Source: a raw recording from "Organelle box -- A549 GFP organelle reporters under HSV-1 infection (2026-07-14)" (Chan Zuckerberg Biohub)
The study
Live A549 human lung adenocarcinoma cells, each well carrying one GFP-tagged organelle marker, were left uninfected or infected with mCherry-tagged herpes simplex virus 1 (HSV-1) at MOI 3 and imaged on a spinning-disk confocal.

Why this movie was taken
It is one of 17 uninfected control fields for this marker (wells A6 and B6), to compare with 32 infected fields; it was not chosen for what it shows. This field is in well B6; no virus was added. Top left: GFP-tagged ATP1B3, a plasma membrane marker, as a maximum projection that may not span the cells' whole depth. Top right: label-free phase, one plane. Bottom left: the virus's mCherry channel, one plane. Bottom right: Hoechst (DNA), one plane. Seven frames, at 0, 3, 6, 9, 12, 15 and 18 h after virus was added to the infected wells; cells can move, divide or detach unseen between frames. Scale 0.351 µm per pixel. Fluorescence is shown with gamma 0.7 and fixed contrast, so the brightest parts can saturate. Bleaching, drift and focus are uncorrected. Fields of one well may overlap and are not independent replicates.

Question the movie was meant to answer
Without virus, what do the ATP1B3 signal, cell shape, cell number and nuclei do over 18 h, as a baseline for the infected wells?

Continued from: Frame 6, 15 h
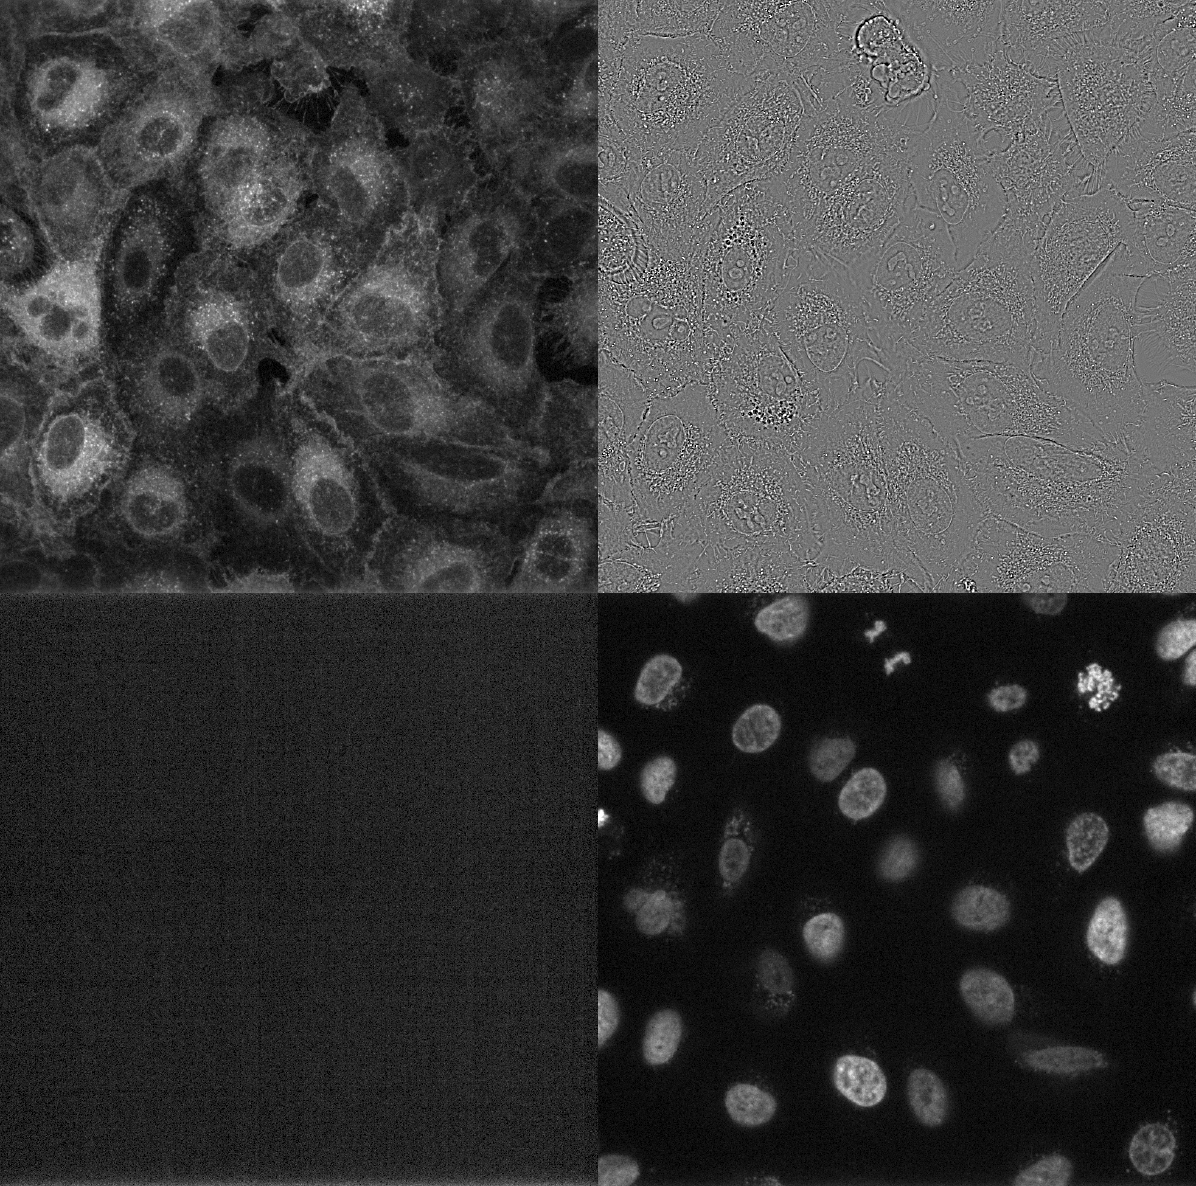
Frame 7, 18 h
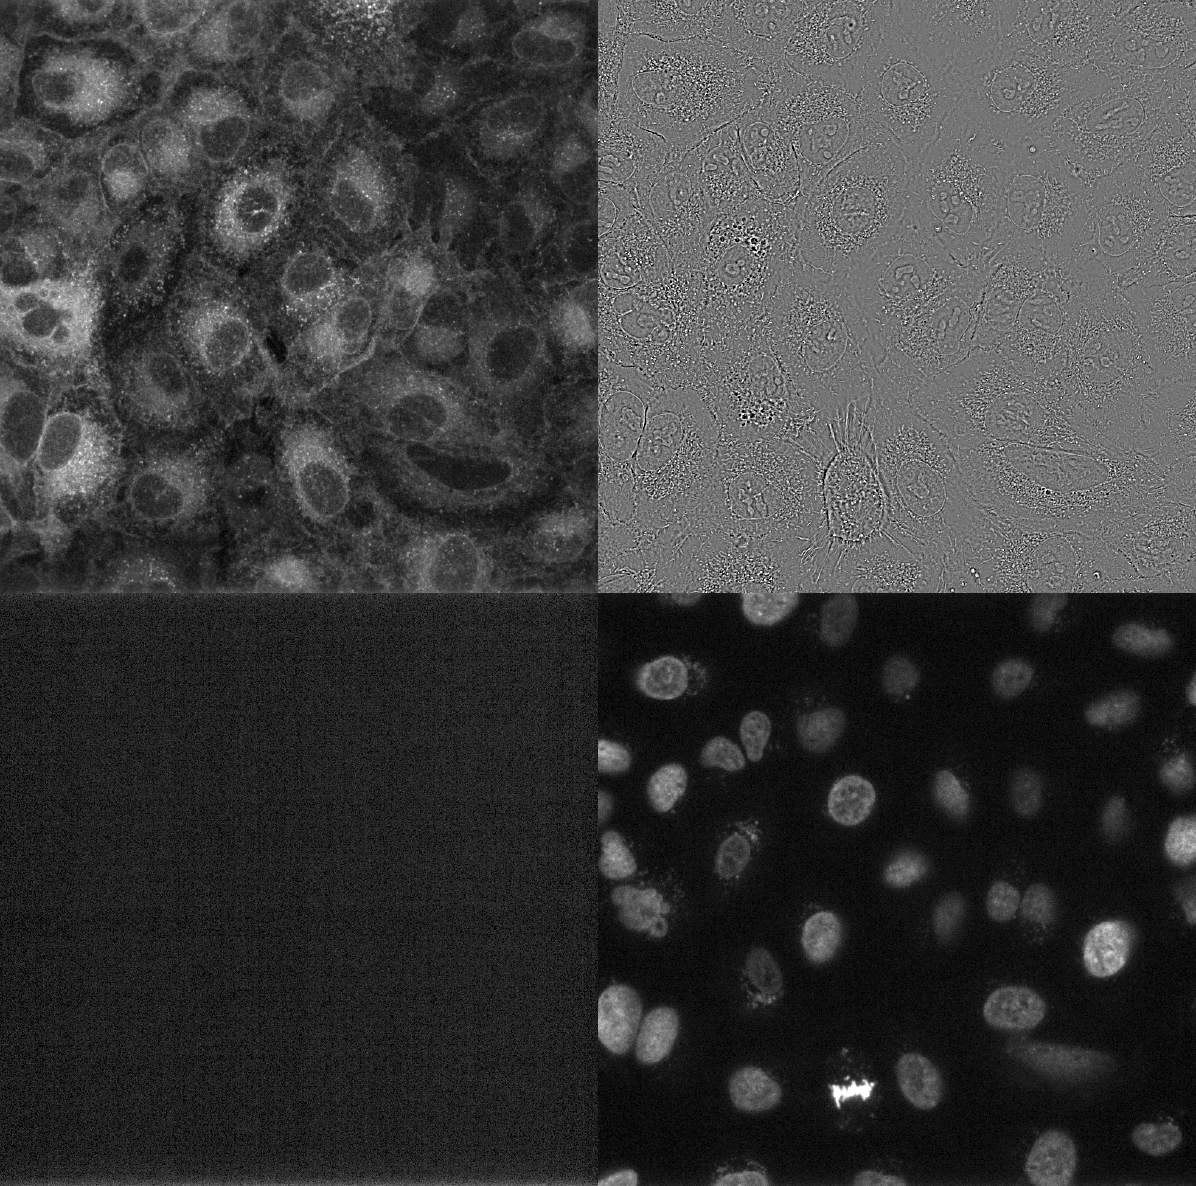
The cells keep proliferating and complete divisions begun earlier. Where one cell was splitting at 15 h, two interphase nuclei now lie about 30 µm apart in flattened cells, so its daughters have probably decondensed their chromatin and respread. The cell with condensed chromosomes is gone, and two nearby nuclei about 27 µm apart may be its daughters. Two also lie where the rounded cell was cut by the border. The small paired nuclei seen at 15 h have grown by more than a third, as daughter nuclei do when they expand in G1. Two close pairs of small nuclei, each near where a single larger nucleus sat, suggest further divisions unseen between frames. Beside one pair, two more small nuclei hint at another, though crowding leaves the sister pairs uncertain.

Elsewhere in the sheet, a flat interphase cell has reached metaphase: its chromosomes form a compact plate and its narrowed body remains tethered by retraction fibres. ATP1B3 is weak there, but this cell was already about a quarter dimmer than the field median as a flat cell at 15 h, so it probably carries less of the tagged protein rather than losing it in mitosis.

Visible nuclei reach the mid-forties, and the border gaps have mostly closed, leaving less than 1% bare. Mitosis usually takes about an hour, so missing mitotic figures in earlier frames was weak evidence against division. The vacuole-rich cells and lobed nucleus persist. Uninfected cells thus stay mostly spread, fill their space and multiply, with surface and perinuclear ATP1B3 retained.

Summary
These A549 cells used migration, adhesion and division to turn a patchy sheet into a nearly continuous layer. ATP1B3, the Na⁺/K⁺-ATPase β subunit, marked their surfaces, borders and an intracellular pool near the nuclei. At 0 h about 35% of the field was bare; cells spread and crawled in from several sides, cutting this to 23% at 3 h and 7% at 6 h, and by 9 h they had closed the main opening. Uneven ATP1B3 and phase ridges there suggested overlapping lamellae, which had mostly sorted out by 12 h, although small gaps kept opening and closing.

Division became visible at 15 h: one cell in late anaphase or telophase, one in prometaphase, a third rounded cell with condensed DNA cut by the field border, and one fresh pair of half-sized nuclei. Several gaps at that time lay around these cells, probably opened by mitotic retraction. By 18 h likely daughters had respread, another cell was in metaphase and less than 1% was bare. Two vesicle-rich cells, seen from the start, and one lobed nucleus, seen from 6 h, persisted to the end. Actin and adhesion proteins were not labelled, so the mechanism of closure is inferred.

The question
The movie answers this partly. Without virus, cells changed from a loose sheet with ruffled edges (0 h) to a mostly flat layer (9–18 h), with clear rounding only around mitosis (15, 18 h) apart from two bead-covered cells at 0 h. Visible nuclei rose from nearly thirty to the mid-forties through immigration and division, but sharper focus may contribute, so this is not a growth rate. Most nuclei stayed oval and intact. ATP1B3 remained at the surface and near nuclei. Its median signal over cells fell by about a third, mostly by 6 h, and its brightest puncta became far sparser between 0 and 6 h. Three other uninfected fields, one from this well and two from another, also lost bright puncta by 3 h, so this is part of the baseline and should not be credited to virus. Focus, depth, flattening and bleaching prevent a reading of expression.

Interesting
1. By 15–18 h thin lines of ATP1B3 crossed some dark nuclear ovals, and in three of six nuclei examined they coincided with lines of brighter Hoechst. That favours nuclear-envelope folds lined with dense chromatin over membrane lying above the nucleus. The folds could hold ER-resident β subunit, since unassembled subunits are retained in the ER (PMC8192048). Confidence is moderate for folds and low for unassembled protein. Z-stacks with ER and lamin markers, plus surface labelling of ATP1B3, would test both. The ratio of perinuclear to distant signal fluctuated without a lasting rise.

2. I saw no clear mitotic figures from 0 to 12 h, then several at 15–18 h. Other uninfected fields contain them earlier: a pair of separated chromatin plates at 0 h and anaphases at 9 and 12 h. Late mitoses here therefore probably reflect sparse sampling of few cells, perhaps with some slowing after plating, rather than a shared restart. Confidence is moderate. A FUCCI reporter and 10-minute imaging across fields would test it.

3. The lobed nucleus survived from 6 to 18 h, and its cell's ATP1B3 was already about twice the field median at 6 h, reaching about 2.5 times by 18 h. Failed division could give a polyploid cell with a larger pool, though thickness or higher expression of the tag could also brighten it. Persistence is fairly certain, the cause is not. DNA content, lamin staining, volume measurements and lineage tracking would help.

